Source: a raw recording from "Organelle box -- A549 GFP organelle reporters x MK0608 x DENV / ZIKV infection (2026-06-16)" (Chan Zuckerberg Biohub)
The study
Live A549 human lung adenocarcinoma cells carry one GFP organelle marker and one mCherry virus reporter. Wells combine infection (dengue or Zika virus) or no infection with MK-0608, an inhibitor of viral genome replication, or its solvent DMSO. The collection allows these conditions to be compared; this field was not chosen for what it shows.

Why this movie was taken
It belongs to the dengue plus MK-0608 (30 µM) arm; the same marker was filmed in uninfected and DMSO wells. Top left: GFP-G3BP1, a stress-granule marker (maximum projection, perhaps not the full cell depth). Top right: label-free phase, one plane. Bottom left: mCherry pAL40, a dengue infection sensor; from general knowledge, such sensors are anchored in the endoplasmic reticulum and move into the nucleus when cut by the viral protease. Bottom right: merge, GFP green, mCherry magenta. Spinning-disk confocal, 0.353 µm per pixel. Four frames, at 0, 6, 12 and 18 h after the first; filming began a few hours after virus was added, exact time and dose not given. Cells can move, divide or detach unseen between frames. Display gamma 0.7, fixed contrast; bright parts can saturate. No bleaching, drift or focus correction was added.

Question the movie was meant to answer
In dengue-exposed cells given MK-0608, do the distributions of G3BP1 and the sensor, or the cells themselves, change over 18 h, and if so, when and in which cells?

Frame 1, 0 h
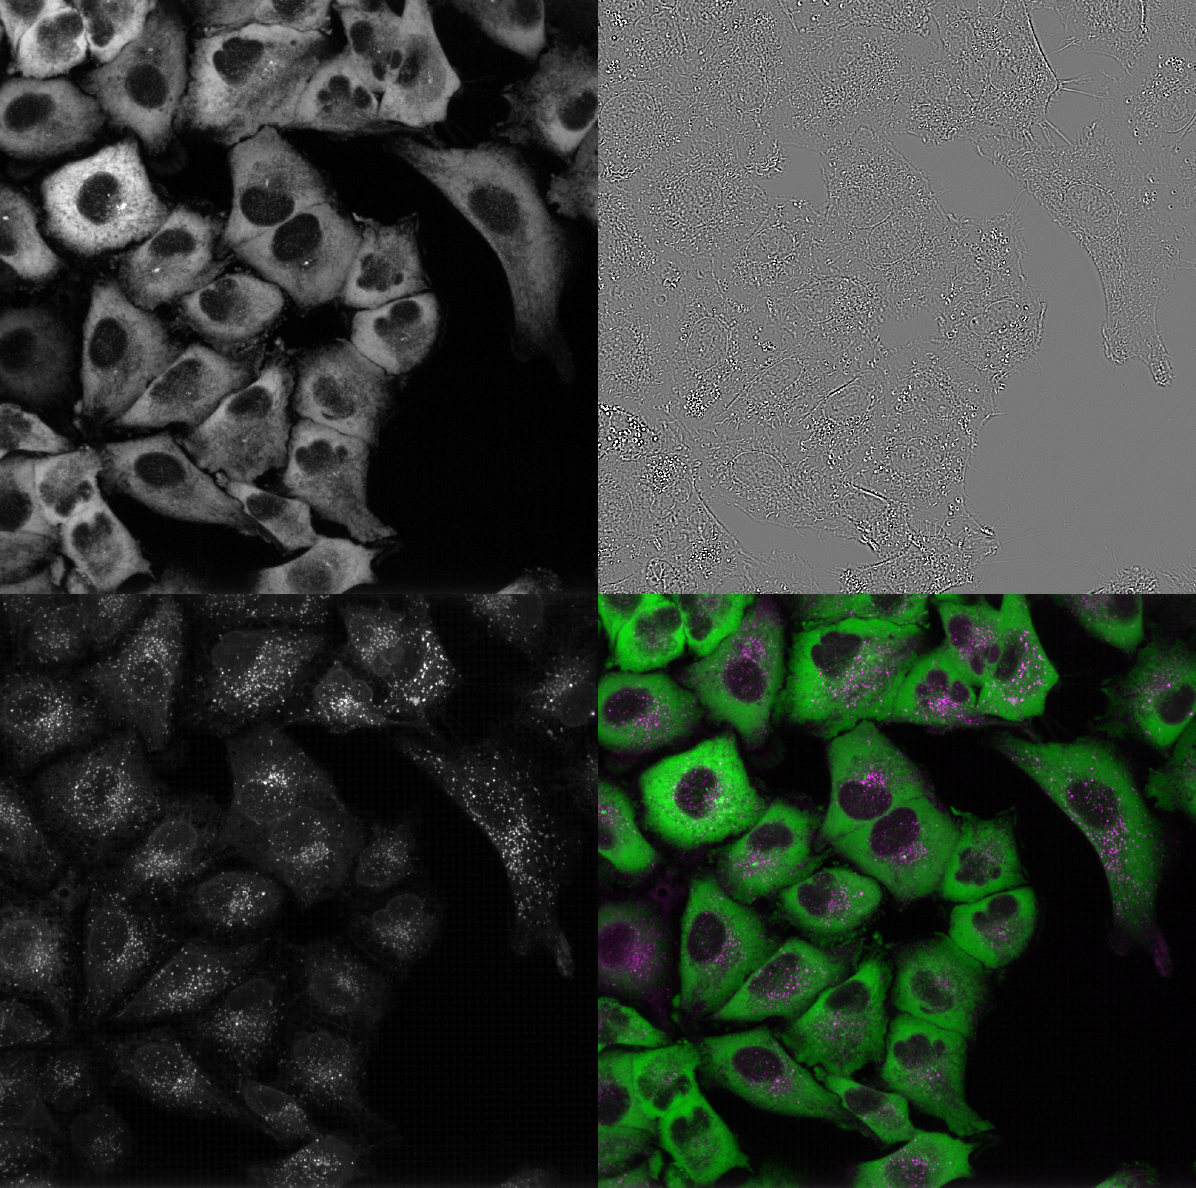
These A549 lung carcinoma cells report on two arms of infection. G3BP1 is an RNA-binding protein that normally stays dispersed in the cytoplasm; when stress stalls translation, it condenses with untranslated mRNA into stress granules. In other cells dengue often suppresses this response [PMC6613768]. The sensor reads viral protein activity: NS2B-NS3 protease made at the ER should cut it and send its mCherry into the nucleus, as a similar ER-anchored reporter does [PMC9640912]. MK-0608, a nucleoside analogue, blocks the viral polymerase, so incoming genomes could still be translated, but without amplification little protease should build up. The movie asks whether the cells stay quiet under this block.

At the start, the cells are spread and attached, many in contact with neighbours. G3BP1 fills their cytoplasm and is largely kept out of nuclei, with expression varying between cells. Several cells hold one or a few bright specks near the nucleus, too few for a widespread stress-granule response; uninfected cells carry the same specks, so they are not a sign of dengue. The sensor lies where uncut protein should be, in a dim cytoplasmic mesh and a rim around many nuclei, as expected for ER and nuclear envelope. Brighter perinuclear puncta lie over it, probably including mCherry in lysosomes. Some nuclei carry a faint haze, but none stands out as strongly filled, so there is no clear sign of cleavage, though this cannot show which cells took up virus. Several nuclei are deeply lobed; uninfected cells without drug show the same, so this is a trait of the line.

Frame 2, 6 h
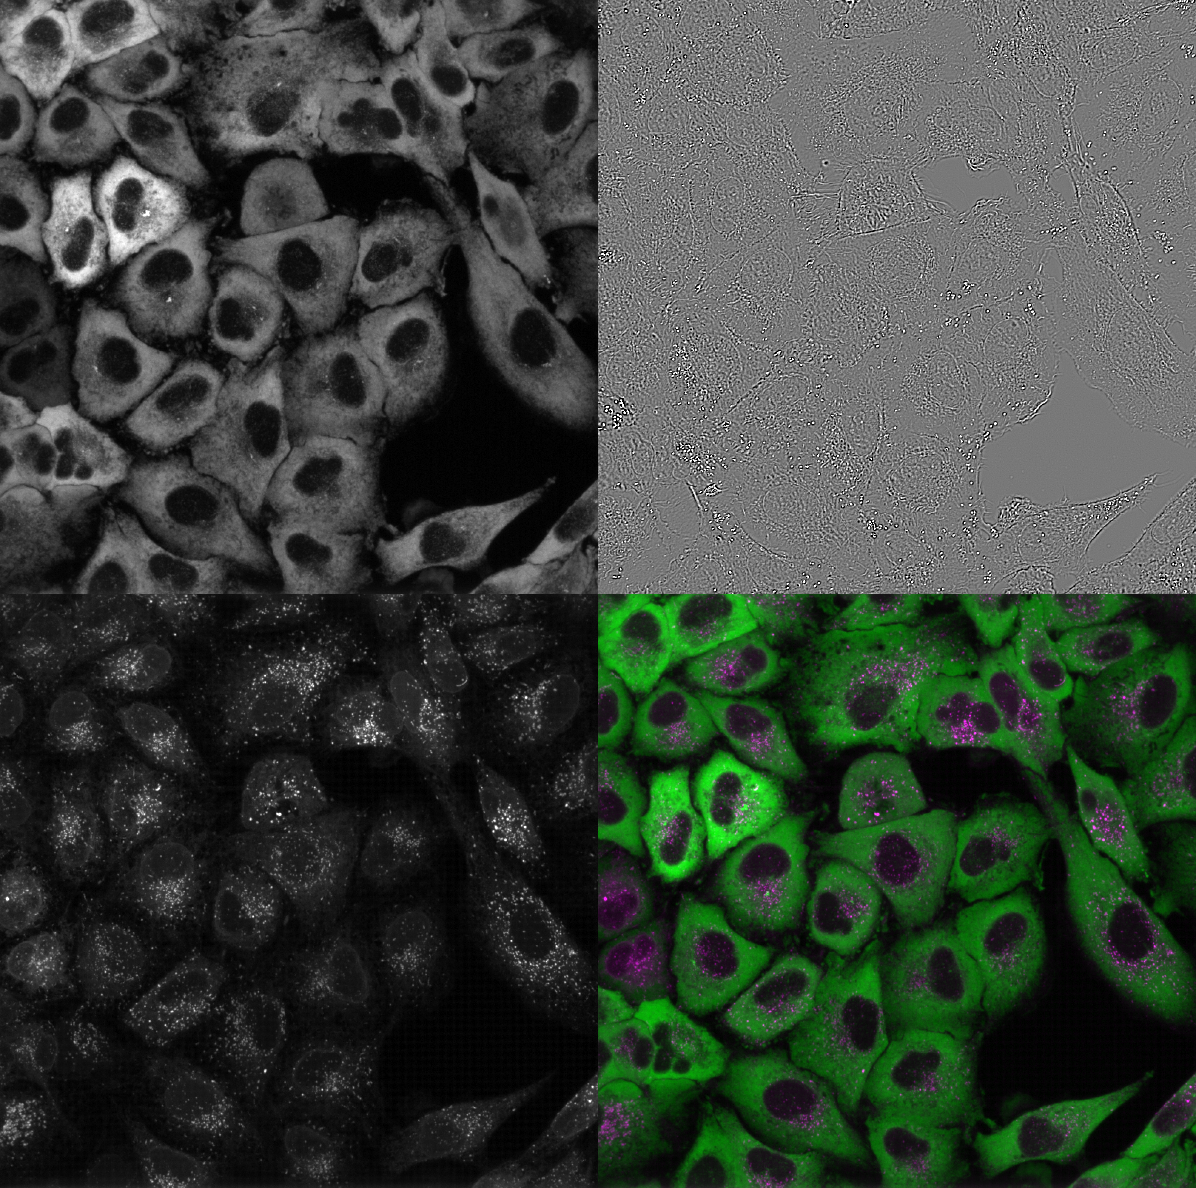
The cells go on migrating and probably proliferating, with no sign of a spreading stress or infection response. The strongest G3BP1 expressor has apparently divided: two smaller, similarly bright neighbours now lie where one was. A weakly expressing cell at the edge of the field also has a dim partner, by division or because a neighbour moved into view. No division was caught. One smooth, rounded cell above the central cluster has lost its clear nuclear void, and its sensor puncta surround a faint central shadow. It is probably in mitosis, with the nuclear envelope open to cytoplasmic G3BP1, though rounding from injury could look similar.

Elsewhere G3BP1 stays dispersed, and the few specks beside nuclei remain sparse, so translation has probably not stalled widely. The sensor keeps its dim ER pattern and perinuclear puncta, and no nucleus fills strongly with mCherry. This matches uninfected cells, while a dengue field given only DMSO already has about a dozen faintly filled nuclei at this time. Little protease has therefore built up here, as expected if MK-0608 holds back genome amplification, although which cells carry virus is still unknown. Lobed nuclei persist in some cells without obviously becoming more common.

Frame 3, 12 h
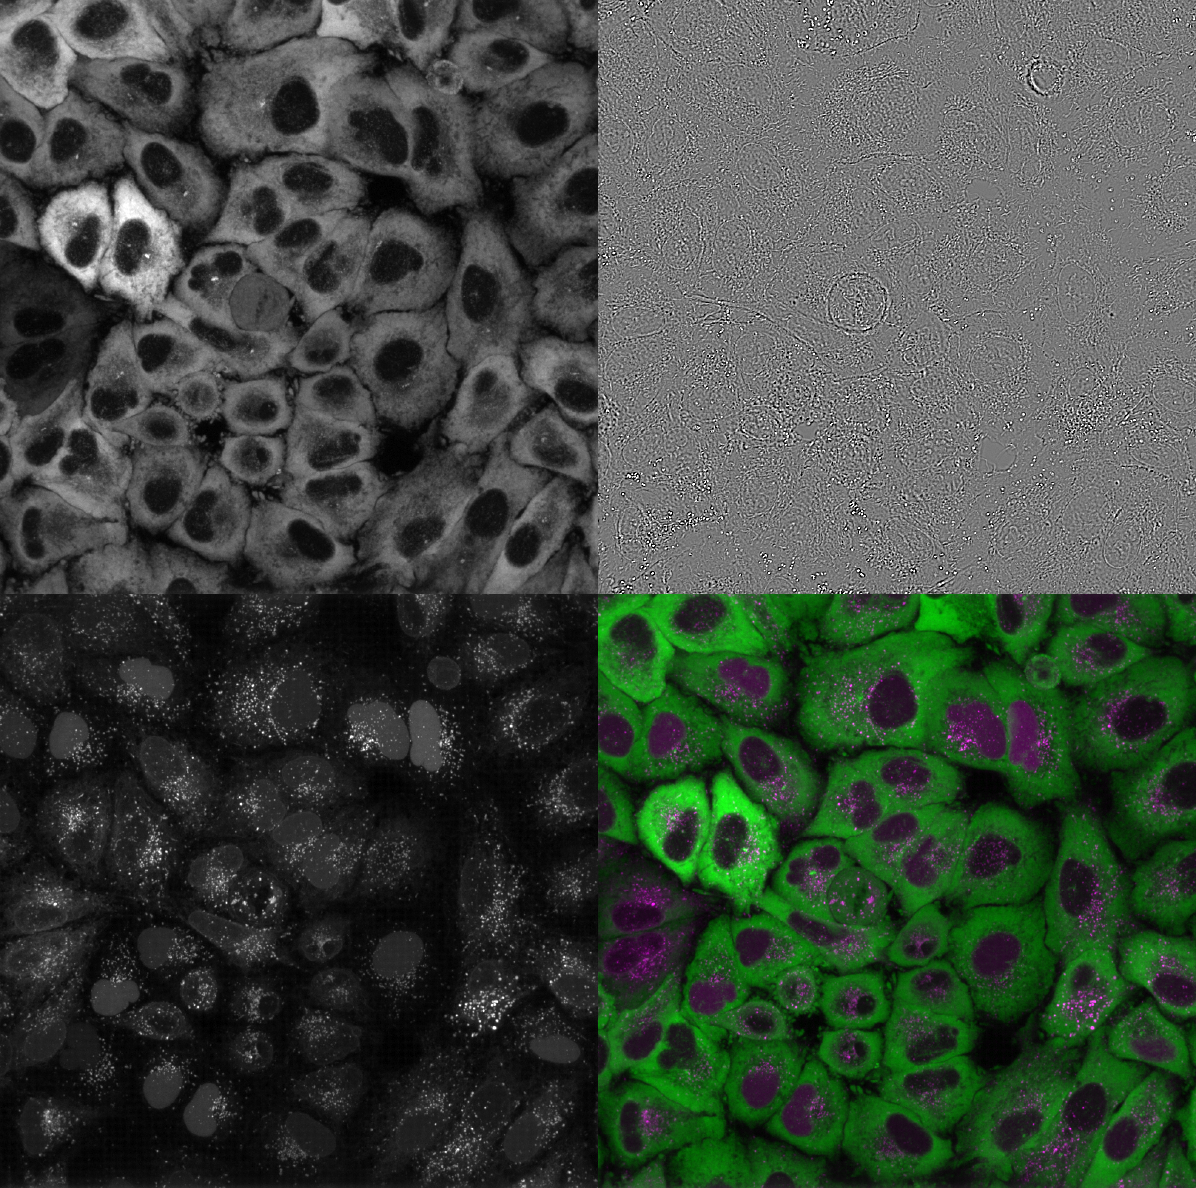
Viral protease has probably become active in a subset of cells. About a dozen of roughly fifty nuclei, including two neighbours in the upper centre, a large cell right of centre and several at lower left, now fill evenly with mCherry where none did at 6 h. In the clearly filled cells the cytoplasm around the nucleus has lost about half of its sensor haze compared with unfilled neighbours, while the puncta remain. The mCherry has thus left the ER for the nucleus, as expected if NS2B-NS3 has cut the sensor. Uninfected fields, with or without MK-0608, show no comparable filling, so neither the drug nor time in culture explains it. Other nuclei, including the strongest G3BP1 expressors', remain unfilled, so infection or its timing differs between cells. MK-0608 has not silenced the reporter everywhere, through translation of incoming genomes or residual replication, but far fewer nuclei are filled than in a dengue field given only DMSO, where most already are.

G3BP1 stays dispersed in the sensor-positive cells, with only rare specks, so they mount no obvious stress-granule response. The population meanwhile grows and nearly closes its gaps. A round cell near the centre excludes G3BP1 from a narrow bar, probably a metaphase chromosome plate, and small cells clustered below it may be recent daughters. A few small rounded bodies could be dying cells.

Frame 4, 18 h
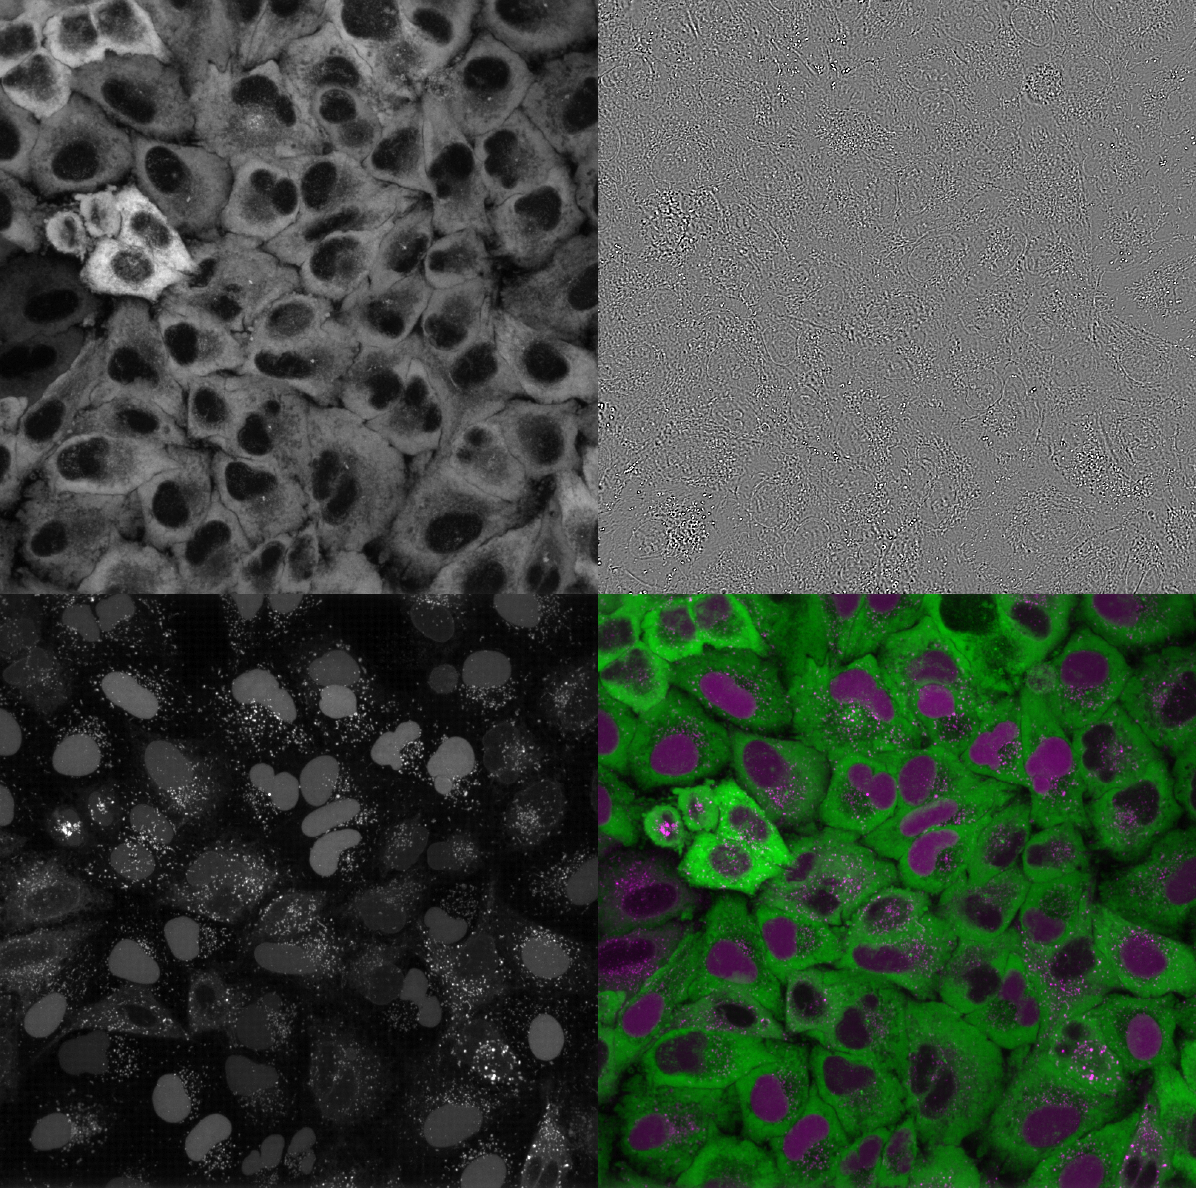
Nuclear sensor signal has spread from a subset to most of the layer: about forty of roughly sixty nuclei now fill with mCherry, about three times as many as at 12 h and many more brightly, while some neighbours stay dim. Filled cells keep scattered puncta but little ER haze. Uninfected fields, with or without MK-0608, still show no comparable filling, so the simplest reading is continuing cleavage by NS2B-NS3, with protease slowly accumulating under an incomplete block. Division of positive cells could add some adjacent filled pairs, and second-round infection is possible.

G3BP1 remains dispersed in most sensor-positive cells, so no widespread stress-granule response follows. One exception, in the upper centre, has fine G3BP1 puncta clustered beside its filled nucleus. They do not coincide with the sensor puncta and are much finer than the coarse granules that a few sensor-positive cells form by this time in a dengue field given only DMSO. They could be small granules or another perinuclear compartment.

The layer is now nearly confluent, so most cells tolerate this state. The round, probably metaphase cell is gone, but its daughters cannot be identified. Where the two strongest G3BP1 expressors lay are two smaller spread cells, their nuclei moderately mCherry-positive, and two shrunken bodies whose sensor has clumped. Division of one and death of the other would explain this, but the six-hour gap hides the sequence.

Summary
Dengue translates its genome at the ER, where NS2B-NS3 protease should cut the sensor and send mCherry into the nucleus; MK-0608 should block the genome copying that amplifies protease. G3BP1 would condense if stress stalled translation. At 0 h and 6 h, these A549 cells kept G3BP1 dispersed and the sensor in a dim ER pattern with perinuclear puncta, with no strongly filled nuclei. By 12 h about a dozen of fifty nuclei had filled with mCherry, and by 18 h about forty of sixty, many more brightly, while filled cells lost their cytoplasmic sensor haze. Uninfected fields, with or without drug, never showed this. Protease therefore probably accumulates slowly, from incoming genomes or incomplete inhibition, although cleavage was not measured directly. G3BP1 formed no widespread granules, even in filled cells. The cells meanwhile migrated, divided (inferred from an apparent pair at 6 h and a probable metaphase plate at 12 h) and grew from a gapped layer to near confluence, with only a few probable deaths.

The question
The movie answers largely. The sensor's distribution changes: nuclei begin filling between 6 h and 12 h in a scattered subset, and most are filled by 18 h. G3BP1 stays dispersed throughout, except for rare specks, which uninfected cells also carry, and one cell with fine puncta at 18 h. The cells become denser, and most remain spread and attached. The control fields help: one uninfected field with DMSO and one with MK-0608 stay unfilled, tying the change to virus. A dengue field with DMSO starts filling by 6 h and is mostly filled by 12 h, so the drug appears to delay protease activity by several hours rather than abolish it. A second field of this drug well also lags behind DMSO, though less. With one well per condition, the size of the delay is uncertain. Six-hour gaps prevent exact timing and reliable tracking. Lack of granules could mean no stress, viral suppression or brief granules missed between frames.

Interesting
First, several neighbouring nuclei brighten together. Four dim nuclei above the centre at 12 h are probably the four there at 18 h, about twice as bright. They may be sister cells that inherited infection, or neighbours infected together; moderately sure of the clustering, unsure of kinship. Frames every 10–15 minutes would allow lineage tracing.

Second, the positive cell in the upper centre at 18 h gathers fine G3BP1 puncta beside its nucleus. These could be small stress granules or G3BP1 near viral RNA; they do not overlap the sensor puncta, which makes mCherry-filled lysosomes less likely. A few sensor-positive cells in the dengue DMSO field form coarse G3BP1 granules by 18 h, so infected cells can make them and the drug arm may simply be behind. Staining for eIF3 or TIA1, viral RNA and LAMP1, plus cycloheximide to dissolve true stress granules, would distinguish these.

Third, deeply lobed nuclei are present from 0 h, occur in both sensor-positive and unfilled cells, and are just as evident in uninfected cells without drug. They need neither virus nor MK-0608, and probably reflect earlier faulty mitosis or chromosomal instability in this line. Scoring lobing with lamin staining would show whether either treatment adds to it.

